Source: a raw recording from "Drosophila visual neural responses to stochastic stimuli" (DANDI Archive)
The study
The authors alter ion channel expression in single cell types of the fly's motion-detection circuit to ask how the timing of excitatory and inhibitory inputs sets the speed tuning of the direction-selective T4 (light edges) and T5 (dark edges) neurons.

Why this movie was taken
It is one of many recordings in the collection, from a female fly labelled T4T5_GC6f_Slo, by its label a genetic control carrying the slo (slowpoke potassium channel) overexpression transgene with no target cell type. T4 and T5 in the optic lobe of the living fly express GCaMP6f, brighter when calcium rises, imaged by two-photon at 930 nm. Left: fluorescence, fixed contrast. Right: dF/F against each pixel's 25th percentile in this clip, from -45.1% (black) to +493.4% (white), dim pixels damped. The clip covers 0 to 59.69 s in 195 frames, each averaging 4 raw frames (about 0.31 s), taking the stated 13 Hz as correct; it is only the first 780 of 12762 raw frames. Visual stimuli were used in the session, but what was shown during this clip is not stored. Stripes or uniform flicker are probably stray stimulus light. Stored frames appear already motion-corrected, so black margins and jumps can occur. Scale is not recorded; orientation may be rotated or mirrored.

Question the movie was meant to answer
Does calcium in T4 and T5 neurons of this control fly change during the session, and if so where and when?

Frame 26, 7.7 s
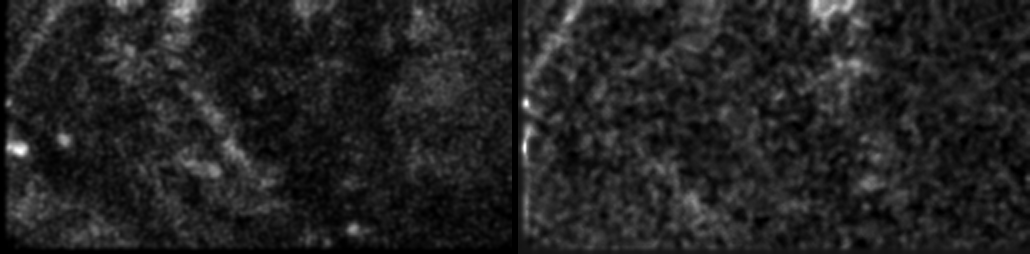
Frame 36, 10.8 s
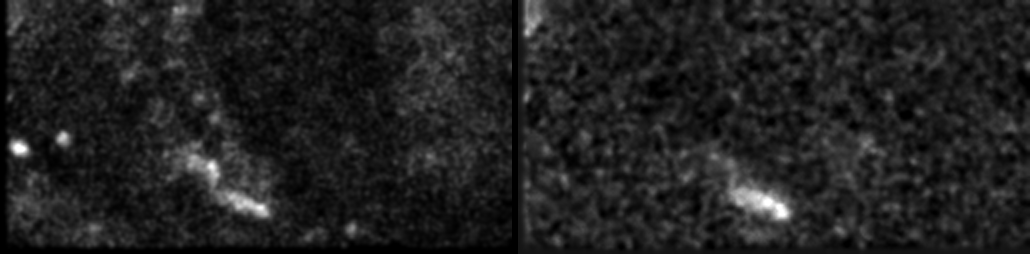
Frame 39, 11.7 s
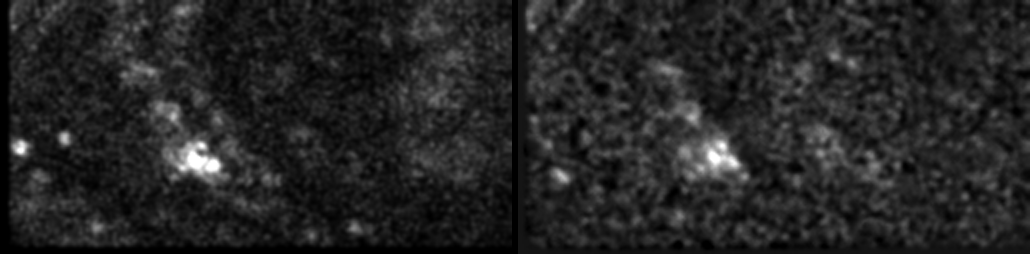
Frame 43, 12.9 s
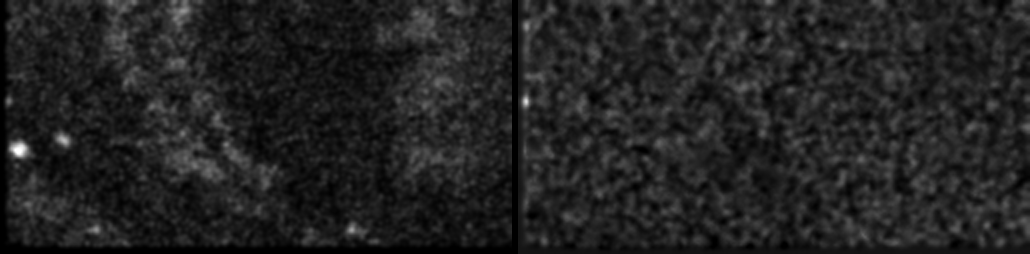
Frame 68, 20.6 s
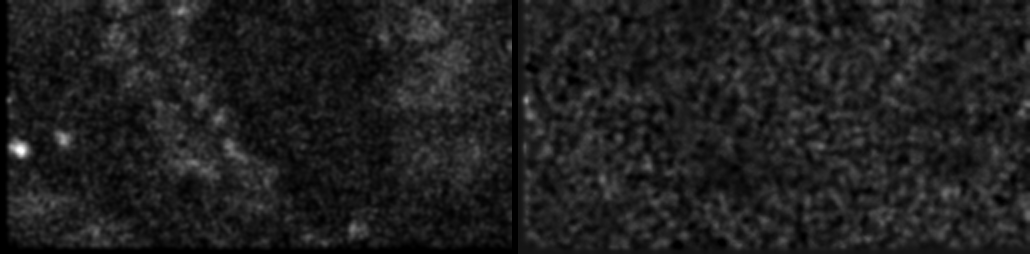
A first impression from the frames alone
An early response comes first in every brightening episode, even when the later band sweep reverses. Seen: gap neurites and the bent process lead at 7.4, 31.1 to 31.4 and 55.4 to 55.7 s, and the lower gap-facing strand brightens near 8.3, 32.9 and 57.8 s. The later band sweep is upward in the first and third episodes but mainly downward in the second. Established: if one edge simply reversed along one axis, places reached first should be reached last on the way back. Inference: reversal along one axis cannot explain both stages. The early set may respond to stimulus onset or luminance, lie off the reversing axis, or belong to differently tuned cells. This questions the simple edge-reversal account in the notes.

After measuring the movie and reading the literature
Same cells light first in two of three brightenings
In one fly's motion-sensing neurons, the same cells lit first in two of three brightenings of the scene and in neither of two darkenings; the wave that followed seemed to run the other way the second time, but the clip ends too soon to be sure, and ordinary direction-specific wiring probably accounts for it.

Two things must be said first. The early set recurs in two of three brightenings, not every one. And the reversal of the later sweep between those two could not be shown: the clip ends during the third, and a centroid test of its last frames is not significant (n 6, rho +0.60, p 0.21).

The brain region filmed holds terminals and neurites of T4 cells, which signal moving light edges, and T5 cells, which signal moving dark edges (established). In the second and third brightenings gap lobes come on at 31.1 and 55.4 s at almost equal strength (dF/F 2.45 and 2.41), with the bent process, then the top of the outer strand and the lower inner strand. Their early maps correlate 0.88, against at most 0.48 for windows away from those trials. In the first brightening the map is unrelated (-0.08): a neighbouring gap arbor glows, and the bent process shows for one frame that coincides with an image jump. Neither darkening recruits the set. That much is seen, in one fly.

Later, the first brightening runs up (p 0.009) and the second down (p under 0.001). The third lights the bottom band, as the first did, and seems to start upward.

In the other flies the shared early set recurs in 1 of 5, faintly; it fails to recur in 2 of 5, and 2 of 5 have no early response to test. All share a slow rise and fall of background light on a 24 s cycle. The first darkening sweeps up in 4 of 4 usable flies and the second down in 3 of 4, but the first brightening is clearly upward in only 1 of 4. Block latencies in this movie do not show reversal among the brightenings.

The data were not projected in depth; four raw frames are averaged, so leads under 0.3 s are invisible, but the leads here are about 1-3 s. Averaging or scaling would not make one set repeat at 24 s. The excerpt, 780 of 12762 raw frames, is what limits the count. Static neuropil shows no focus change, though a lower-left region dips slightly.

The reader's logic also leans on cells firing in both directions; direction-selective terminals largely fall silent for the opposite one. Edges in several directions are a standard opening for such recordings, and layered, retinotopic tuning is known. Varied edges recruiting different known cell groups is the likeliest account, about even odds; light onset, non-directional cells or an incomplete reversal remain open. The cause is untested, and the source paper could not be read.

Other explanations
1) Whole-field light onset drives the early set (about 12%). For: ON only, at trial onset; the dark area of the main movie steps up at 7.4 s (about 12 to 18 units), though that may be glow. Against: in tissue-free corners of three OTHER flies the rise is only 0.12 to 0.22-0.28 by 32.6 s, which assumes the flies' clips are synchronous; ON1 also brightens without recruiting the set. A small local onset is not excluded.
2) Non-directional ON cells or off-target labelled cells (about 15%). For: dark at rest, large sparse neurites, ON only. Against: should fire fully in ON1 (0.27 against 2.4), unless adaptation or session start matters.
3) ON2 and ON3 are simply the same or nearly the same stimulus at first, or the later sweep did not really reverse (about 15%). For: early maps 0.88; ON3 reversal rests on about four frames. Against: bottom band lights in ON3 (z 23) and not in ON2 (z 2.3).
4) Focus shift, motion or display (under 5%). Against: static neuropil and spots stable at 7.4 s; resting images r 0.93-0.97, shifts under 1 px. A lower-left region does dip (0.92 to 0.86 at 8.6 s), and the one-frame bent process at 7.4 s could be motion.

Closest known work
Nearest: PMC13211874 (opened, passages): T4/T5 sessions start with ON and OFF edges in four directions, pseudo-randomised; T4 also responds to full-field ON flashes. Same: kind of stimulus and readout. Differs: other stimulus set-up; no early-set against late-sweep comparison in the passages read. Left as new: only that one sparse set recurred in 2 of 3 light trials of one fly (and weakly in one more).
PMC8769539 (opened, passages): T4/T5 terminals in four layers, six subtypes, retinotopic maps with diagonal tuning. Same: direction- and layer-specific recruitment; differs: tuning maps, not order.
PMC10522332 (opened, passages): 930 nm, 6 to 13 Hz, three screens over 270 degrees, ROIs typed by light or dark edges. A similar rig; no order result seen.
PMC5047565 (opened, few passages): diagonal motion activates regions overlapping those of two cardinal directions; no two-stage response.
PMC5582866 (opened, no matching words; abstract): four direction subtypes of T4 and T5.

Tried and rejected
Same early set in every brightening: rejected, 2 of 3. Early set missing in 721 and 062 as a fair negative: withdrawn for 062, which has no early response, kept for 721. Full-field flash as sole cause: weakened, not excluded. Quiet-pixel luminance within tissue suggested an early step but is contaminated by glow. Focus shift at 7.4 s: not seen in the static neuropil. Block rank latencies in the main movie mix both stages and overlap little (ON1-ON2 n 12); they do not support reversal. Gap arbors as lobula plate layers 3/4: a guess from four strands in 721, orientation unknown.

